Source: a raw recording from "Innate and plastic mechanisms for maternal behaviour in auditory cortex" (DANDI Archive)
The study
Pups away from the nest emit ultrasonic distress calls, and virgin female mice can learn to retrieve them while co-housed with a mother and litter. The authors imaged calcium in excitatory or inhibitory neurons of female auditory cortex during tones, recorded pup calls and calls morphed in tempo, to ask how much call sensitivity is innate and how experience and oxytocin shape it.

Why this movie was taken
It is one of many raw recordings, not chosen for its content. Mouse NV119 (C57BL/6) is a pup-naive virgin, never co-housed, imaged on day 1 of 3 consecutive days as a control for exposure to calls under the microscope. Calls with changed intervals between syllables were played; sound times are not stored. One grey panel shows in vivo two-photon imaging of a calcium indicator (type not recorded) in excitatory neurons; a cell brightens as calcium rises with firing. The clip is an excerpt (raw frames 1055-1288 of 2020), 0-59.14 s, about 0.26 s per frame. It is a 3-frame running mean (0.8 s), so fast changes are blurred; lightly smoothed, fixed contrast, no motion or bleaching correction. Scale is unknown; the view may be rotated or mirrored. The image is noisy.

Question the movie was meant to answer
Do excitatory neurons in a pup-naive female change brightness while tempo-morphed calls are played, and if so, which cells and when?

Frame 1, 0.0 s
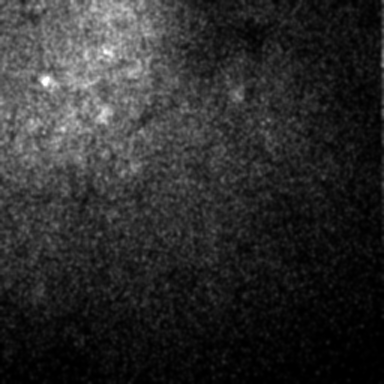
Excitatory neurons of the auditory cortex receive sound-driven input from the thalamus and from one another, while local inhibitory neurons, not reported here, limit when and how strongly they fire. Each spike opens voltage-gated calcium channels. The calcium binds the indicator and is cleared more slowly than the spike, so a burst should appear as a brightening that outlasts it. Pup calls are trains of syllables, and changing the intervals tests whether these cells care about tempo. Because this female has never lived with pups, any sensitivity would not come from co-housing.

At the start, few neurons stand out from the surrounding neuropil, the mesh of labelled dendrites and axons that probably supplies most of the diffuse glow. One compact, very bright body and a few softer, possibly soma-sized patches lie in the brightest tissue, and a fainter candidate cell sits apart in dimmer cortex. That gradient need not mean regional activity; uneven expression, focal depth or overlying vessels could produce it. Nor does one frame separate firing from high resting fluorescence: the brightest body could be an active neuron, a strongly expressing or unhealthy cell, or a process crossing the plane. Only a rise and decay over time would indicate activity, and without sound times even that could be spontaneous.

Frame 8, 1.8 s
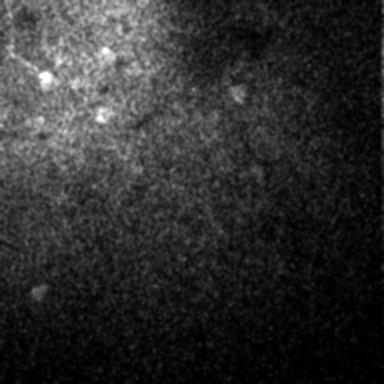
The brightest body now looks like a neuron with a long, bent process, probably a dendrite, which makes a process merely crossing the plane less likely. The process is absent at 0.5 s, clear by 1.0 s, strongest near 1.3 s and somewhat weaker by 1.8 s, while the soma stays bright and looks broader. One explanation is a burst: back-propagating spikes would open calcium channels along the dendrite, and this thin branch would clear calcium faster than the soma.

The brain is moving at the same moment, so a shift in focal depth explains the wider pattern at least as well. The cells slip sideways together by roughly a sixth of a soma's width from about 0.3 s and are back in place by about 1.5 s. The soma nearby, the isolated cell and a distant cell also become more distinct, while dark gaps, possibly vessels or unlabelled cell bodies, emerge in the neuropil. Calcium entry alone would not readily create those gaps. The plane may have moved onto the dendrite, then toward the soma, so this is not yet evidence of a shared response to calls.

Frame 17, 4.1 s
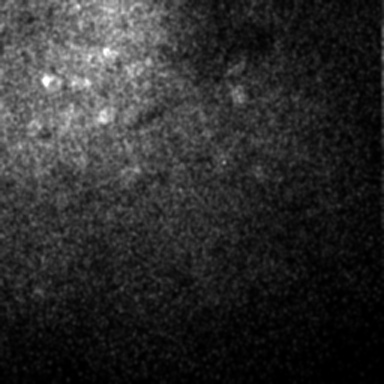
The brightest neuron's dendrite stays visible until about 3.1 s, weakens by 3.3 s and is gone at 4.1 s, while its soma remains bright. Its stretch nearest the soma is as bright at 2.3 s as at 1.3 s, while the part beyond the bend fades steadily and is lost by about 3 s. This weakens the idea of rapid calcium clearance from a thin branch, because the near stretch recovers after its first dip. The soma ends as a bright spot beside a dimmer, rounded part. A drifting focal plane explains these changes of shape more easily than firing does.

The neurons do not change together. The upper soma in the bright tissue brightens around 3.1-3.6 s and partly subsides by 4.1 s, the best candidate here for a brief calcium transient. The soma below it stays bright, briefly crescent-shaped, perhaps because the indicator is sparse in its nucleus. The distant cell fades steadily. Tissue tilt could still produce such opposite changes, so no response to calls can be assigned.

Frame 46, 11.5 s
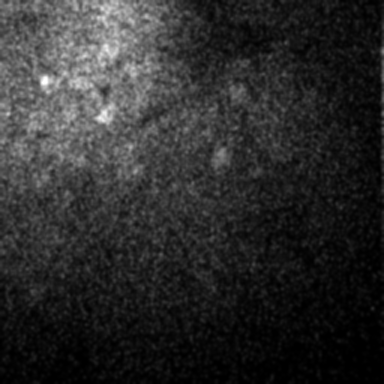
A neuron in the dimmer cortex, below the isolated cell, is now the best candidate for a calcium transient. It is barely visible at 5.4 s, emerges at 6.7 s, is compact and bright at 7.7 s, fades by 10.2 s and returns, broader, at 11.5 s. Two bursts could explain this. However, the rounded part beside the brightest soma is lost or weak at 7.7 and 11.5 s and clear at 10.2 s, so a rocking focal plane probably contributes.

At 7.7 s separate thin processes also stand out in the bright tissue: a V-shaped branching one and a beaded one, probably dendrites or axons. They are gone by 9.0 s, apart from a spot beside the dark gap that was already bright at 6.7 s. Dendritic calcium entry is possible, but their near-simultaneous appearance also fits tissue movement. The lower soma stays bright throughout, so there is no uniform population response, and none can be tied to calls.

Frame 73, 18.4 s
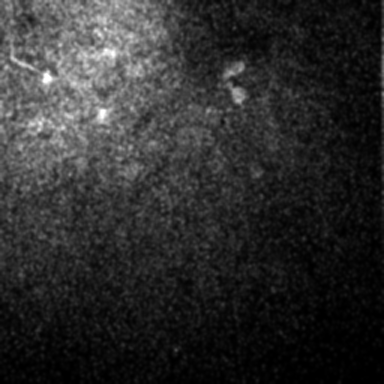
The isolated neuron in dimmer cortex gives the strongest evidence so far for a burst of firing. It is faint at 13.8 s, peaks at about 14.6 s with a short process, and dims more slowly through 18.4 s. This rise in under a second and slower decay fit calcium entering during spikes and then being cleared, and the neuropil does not brighten with it. The neuron below peaks earlier, at about 12.0 s, and decays until about 16 s, completing the second rise that began at 11.5 s. The brightest body peaks near 12.5 s and the distant cell near 13.1 s, so several cells rise within a second or so of one another before the isolated cell does; shared input or chance could explain that.

An elongated body beside the isolated cell, perhaps another neuron, gives a small, brief rise of its own at about 16.6 s, falls back by 17.9 s and climbs again at 18.4 s while its neighbour stays low, so these two are not synchronous.

The brightest body nearly vanishes at about 17.7 s, then returns at 18.4 s with the same bent dendrite seen near the start. That repetition is compatible with recurring focal movement, or with calcium filling soma and dendrite together. Such a small, easily lost body may be a dendritic segment, so calling it a soma was too confident. Without sound times, none of these bursts can be called call-evoked or spontaneous.

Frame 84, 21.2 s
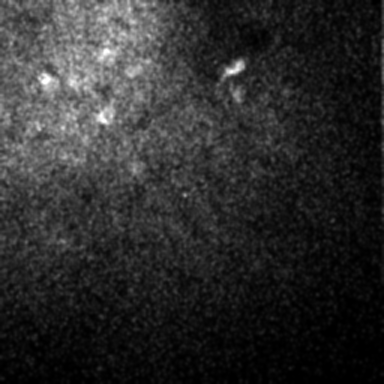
The elongated body beside the isolated neuron now gives a second good candidate for a burst of firing. It brightens sharply from 18.4 to 19.5 s, stays near its peak through about 20.2 s and has begun to dim by 21.2 s, with a short tapering process that suggests a separate neuron. Repeated spikes could hold calcium high before clearance takes over. Its neighbour keeps fading from its earlier burst, so the two are active at different times, as might happen if they receive different inputs. A focal shift could favour one cell over the other, and no sound time links either to a call.

In the bright tissue, movement probably dominates. The bent dendrite loses its outer part by 20.0 s and the rest by 21.2 s, while a dimmer rounded part appears beside the bright spot, repeating the sequence of the first 4 s. The lower soma broadens into a partial ring, consistent with an indicator-poor nucleus coming into focus, rather than clear firing.

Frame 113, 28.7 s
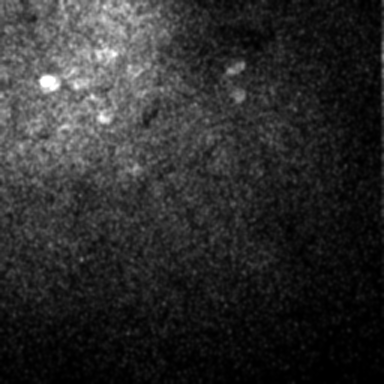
The elongated neuron in dimmer cortex fires again before its calcium is cleared. After losing about two-fifths of its first peak by 21.0 s, it climbs to a second peak at about 21.8 s, so its several seconds of high signal are at least two bursts close together rather than one plateau. Most of the fall then comes between 22.5 and 25.1 s, while its isolated neighbour stays faint, which argues against a focal shift dimming both. At 28.7 s its body is just starting to brighten again, without the earlier bright process; that could be new firing or refocusing.

The brightest body in the bright tissue peaks near 23.0 s, dims by 26.1 s, then rises sharply between about 27.9 and 28.7 s. The bright spot and its rounded neighbour now merge into one filled oval, making a soma more plausible than the dendritic segment I suggested. Both rises take about a second, with a fall over several seconds after the first, which fits calcium entering and being cleared, and nearby cells do not brighten equally. However, the dark gap, possibly a vessel, changes shape too, so movement may contribute, and neither rise can be tied to a call.

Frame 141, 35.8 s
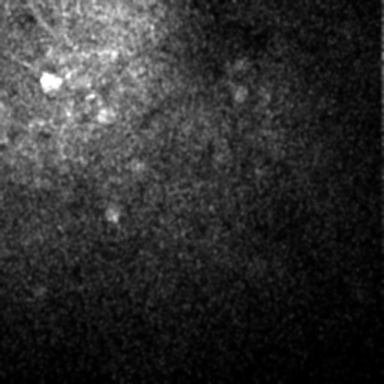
Several excitatory neurons now rise close together, the clearest hint so far of shared input. Between 28.7 and 30.0 s, two widely separated neurons emerge from dim tissue, while the elongated neuron sharpens and shows its tapering process again, making new firing likelier than the refocusing I offered at 28.7 s. All three fade over the next few seconds, as expected when calcium is cleared after a burst.

The brightest neuron stays high to 30.0 s, shrinks to a spot by 32.3 s and is faint by 34.6 s, then refills abruptly by 35.8 s. Thin, probably dendritic processes and puncta appear around it, the neuropil brightens, and one of the two emerging neurons returns. Synchronous synaptic drive could do this. The lower soma changes little and the dark gap stays in place, which weakens a large focal shift, though the newly visible processes keep a small one possible. A call or spontaneous network activity could be the trigger.

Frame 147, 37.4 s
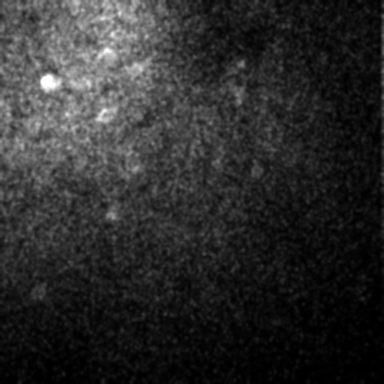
Calcium is probably being cleared after the joint rise around 35.8 s, while a small focal shift reshapes some cells. The brightest neuron peaks at about 36.1 s and declines slowly, the neuron that returned with it loses roughly half its rise by 37.1 s, and the glow of the neuropil falls back to its earlier level by 37.4 s. A fall shared by separate cells and by the neuropil fits the end of a common bout of synaptic drive and firing. The cells hardly slip sideways here, though an axial shift would not show that way.

The thin processes around the brightest neuron fade by 36.4-36.6 s and a nearby bright spot is almost lost by 36.9 s. As they go, the upper soma gains a bright cap and the lower soma changes from a filled patch to a broken ring by 37.1-37.4 s. A ring is expected when the plane cuts through cytoplasm around an indicator-poor nucleus; decaying calcium alone would not readily reshape both cells. Focal movement may therefore have helped to reveal the processes at 35.8 s, leaving synchronous drive plausible but unproven. The brightest neuron ends as a round spot with a dim side lobe. No call response can be assigned.

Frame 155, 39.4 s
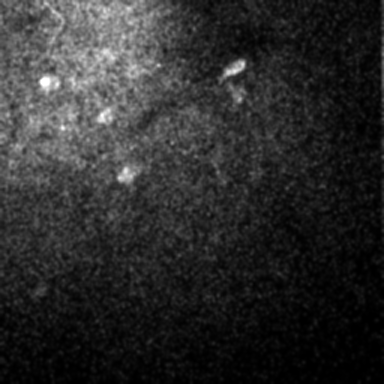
Two excitatory neurons brighten within about a second of each other, which could mean paired bursts of firing. The elongated neuron is faint until 38.1 s, rises from 38.4 s, peaks at about 38.9 s and is still very bright at 39.4 s with its tapering process. A neuron at the edge of the bright tissue first strengthens as a broad, soft patch at about 37.6-38.1 s, dips, then becomes abruptly compact and bright from 39.2 s. Calcium entry could brighten both, but would not readily shrink the second cell's outline, so that cell may also be coming into better focus.

Meanwhile faint rings, probably cytoplasm around indicator-poor nuclei, pass through view near the lower soma around 38.4-38.7 s. The upper soma then loses its bright cap and the dark gap lengthens like a vessel. A thin bent process appears above the brightest neuron at 39.2-39.4 s. It lies apart from the dendrite seen at 1 and 18.4 s, so it is probably a branch of another cell; it could be filling with calcium or crossing the plane. Sideways movement is slight. The elongated neuron's neighbour does not brighten with it, which favours firing in one cell. Neither rise can be assigned to a call.

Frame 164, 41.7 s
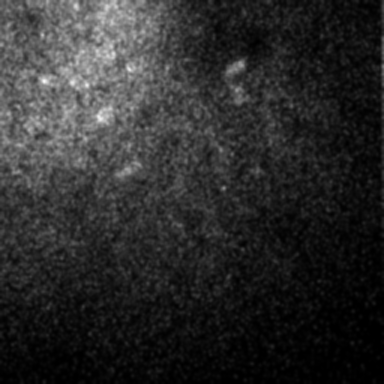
Calcium is probably falling in the two neurons that brightened together near 39.2 s, though focal movement shapes the decline. The elongated neuron stays fairly close to its peak until about 40.2 s, has lost half its rise by about 41 s, and its tapering process is gone by 41.7 s. Its isolated neighbour stays faintly visible, which suits clearance in one cell better than a general loss of focus. The neuron at the edge of the bright tissue fades more steadily from 39.9 s, but it also flattens into a narrow strip, which clearance alone would not readily produce.

The thin bent process above the brightest neuron disappears by about 39.9 s. The brightest neuron's body then shrinks to a weak spot as small puncta appear beside it, and the dark gap blurs by 41.7 s, all consistent with a drifting plane. The upper soma regains a bright patch around 40.5-41.0 s and loses it again, a possible brief transient. The lower soma persists, so the decline is not uniform, and none of these changes can be tied to a call.

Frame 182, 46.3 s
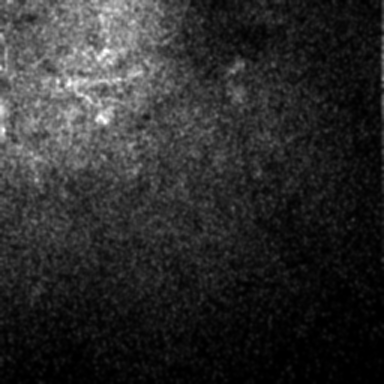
The elongated neuron probably fires another short burst. It dims to its resting level by about 43.5 s, rises from about 44.0 s to a peak at 44.8 s with its tapering process, and has nearly returned to rest by 46.3 s. The rise takes under a second and half the signal is lost in about 1-1.5 s, not clearly faster than this cell's fall after its burst near 29 s. Calcium clearance is therefore enough to explain the decline, and its neighbour stays faint throughout.

In the bright tissue a V-shaped pair of thin, probably dendritic processes is faint at 45.6 s and sharp by 46.3 s. It lies lower than the V seen at 7.7 s and opens the other way, so it is a different branch and not a familiar arbor coming back into focus. One limb reaches toward the lower soma, but continuity is unproven. A bright body and a fine process also appear at the field's margin, and the upper soma gains a brighter patch. These could light together through shared synaptic drive, or through a small axial shift, since the established cells barely move sideways. The neuron at the edge of the bright tissue softens and is nearly lost by 45.6 s. No change can be tied to a call.

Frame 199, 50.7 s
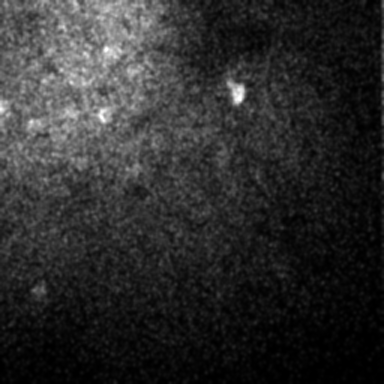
The isolated neuron in dimmer cortex probably begins a second burst of firing at the end of this interval. The bright cell is the lower of the adjacent pair, in the same place and with the same short process as in the burst near 14.8 s. It stays dim through 49.2 s, strengthens slightly by 49.9 s and is very bright by 50.7 s, as expected if spikes load soma and process with calcium. Its elongated neighbour stays faint and the neuropil does not rise with it, which argues against shared drive. The cells hardly slip sideways. The dark gap, sharp from 47.1 to 49.9 s, blurs as the cell brightens, so refocusing may contribute; a slow decay would support firing.

The distant cell rises earlier, from about 48.6 to 49.4 s, then fades slightly, so the two are not synchronous. In the bright tissue the V-shaped processes go piece by piece: the limb toward the lower soma is lost by about 47.4 s and the other by about 48.4 s, leaving a spot where they met. The lower soma changes from patch to crescent to partial ring, supporting focal movement there. Neither rise can be tied to a call.

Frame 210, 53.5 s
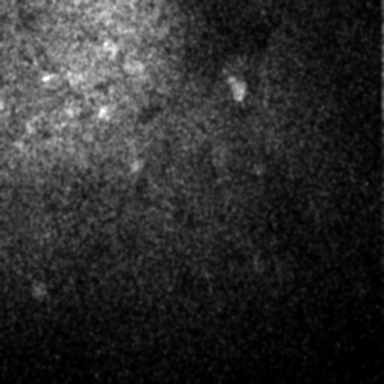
The burst in the isolated neuron of the dimmer-cortex pair peaks here, and its calcium is being cleared. Soma and short process brighten to a peak around 51.2-51.7 s, then dim, and both are still visible at 53.5 s. This rise in about a second and slower fall strengthens the case for firing I made at 50.7 s. The cell keeps nearly the same outline until about 53 s and its neighbour stays faint, so drive specific to this neuron is more likely than input shared by the pair. The distant cell brightens a second time from about 52 s and is still raised at 53.5 s, some two seconds after the isolated neuron began, so the two are again staggered.

Brain movement probably exaggerates the last part of the fall. From about 53.3 s the cells slip sideways together by roughly a sixth of a soma's width, and the neuron drops below the smooth decay it had followed. By 53.5 s the dark gap is sharper, other gaps open in the neuropil, and a compact body, probably the earlier brightest neuron, stands out as the cell at the edge of the bright tissue emerges. The lower soma goes from crescent to filled patch to compact spot, again suggesting a changing plane. No call can be assigned as the trigger.

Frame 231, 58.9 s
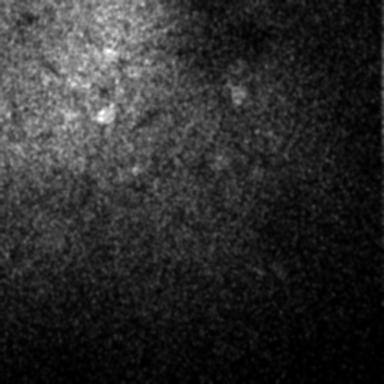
The isolated neuron of the dimmer-cortex pair is probably still clearing calcium from its one burst. Its soma and short process look brighter again at 54.3-55.3 s, but only as the tissue slides back toward its usual place after the slip that began near 53.3 s. Its brightness then rejoins a single smooth decay, with a time constant near 4 s, running from the peak at about 51.2 s. The dip and recovery therefore fit movement better than extra spikes. The cell dims gradually through 57.9 s and is weak and patchy at 58.9 s, close to its resting level.

The brightest neuron's compact body shrinks, is bright again at 55.3 s, then is almost lost by 57.1 s. Over the same seconds the lower soma turns from an elongated patch into a rounded, partly hollow body and is fuller by 58.9 s, and a narrow dark gap opens near the fading cell, so focal movement probably drives both changes. The distant cell also fades out. Calcium in these excitatory neurons shows no common rise, and without sound times none of it can be tied to a call.

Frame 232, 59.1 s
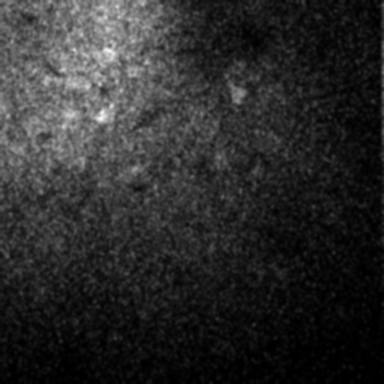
No excitatory neuron clearly starts or ends a burst in this last quarter second, which is too short, given the averaging over 0.8 s, to separate calcium clearance from flicker. The lower neuron of the dimmer-cortex pair stays weakly bright and filled, and its upper neighbour remains faint. The lower soma in the bright tissue dims on one side while keeping its bright spot, and small dark gaps nearby look slightly sharper; a small focal shift or noise fits this better than falling calcium.

Over the whole excerpt, the best evidence for firing is in the dimmer-cortex pair, whose bursts rise within about a second and decay more slowly. The neuron below them, the distant cell and the neuron between the distant cell and the bright tissue show rises and falls of the same shape. The brightest neuron does too, but its changes are harder to separate from movement. Whether these pup-naive cells respond to call tempo cannot be decided without sound times.

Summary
Auditory cortex excitatory neurons fire when thalamic and recurrent input outweighs local inhibition. Spikes let in calcium, which is cleared more slowly. In this naive female, a handful of neurons brighten in separate bursts that rise in about a second and lose half their signal in roughly 1-2.5 s, with occasional near-coincidences rather than steady population activity.

The clearest are an adjacent pair in dimmer cortex. The lower, isolated cell bursts twice, peaking near 14.6 and 51.2 s at the same place and with the same short process. Its elongated upper neighbour peaks near 16.6 (small), 19.7, 21.8, 29.2, 38.9 and 44.8 s. The neuron below them peaks near 7.4 and 12.0 s, the distant cell near 13.1, 30.2 and 49.4 s, and a neuron between the distant cell and the bright tissue near 30-31 and 35.6 s.

In the brighter tissue, a very bright neuron shows similar rises near 12.5, 23.0, 29 and 36.1 s and is almost lost by 59.1 s. Several thin, probably dendritic processes each appear for a few seconds at most. Cell outlines change with focus here, so this firing is less certain.

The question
The movie answers the question partly. Some excitatory neurons do change brightness, most convincingly the dimmer-cortex pair, the neuron below them, the distant cell and the neuron between that cell and the bright tissue, at the times above. Real brain movement is present too: the cells slip sideways together near 0.3-1.3 and 53.3-55.6 s, and the dip and recovery of the lower cell near 53.5-54.3 s follow that slip. Most other bursts come with little sideways movement, although shifts in depth cannot be excluded. Whether any cell responds to tempo-morphed calls is not answered at all: without sound times, evoked and spontaneous firing look alike, and one naive animal cannot show what is innate.

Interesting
1. The adjacent pair are active at different times: none of the upper cell's peaks coincides with either burst of the lower cell. They may receive different inputs or inhibit each other through interneurons. I am fairly sure of the timing and unsure of the cause. Volumetric imaging aligned to sounds, then paired recordings, would test this.

2. Some cells rise nearly together: the brightest, upper and distant cells within about a second near 28-29 s, and the brightest cell and the one between the distant cell and the bright tissue at about 35.3 s, when the neuropil also brightens by about 8%. Shuffling each cell's timing suggests the rises cluster slightly more than chance, but no single cluster stands out. A call, correlated spontaneous activity, which has been recorded in awake mouse auditory cortex (PMC6968873), or movement could do this. Confidence is low; sound times and longer recordings would settle it.

3. The bent dendrite of the brightest neuron appears near 1-3 and 18-21 s, with its inner part again near 35.8 s, but the V-shaped processes at 7.7 and 46.3 s and the bent one at 39.4 s are different branches. Dendritic calcium or small shifts in depth could reveal them; a change of depth can make some structures brighten while others dim (PMC7318612). An activity-independent second label plus behavioural video would distinguish them.

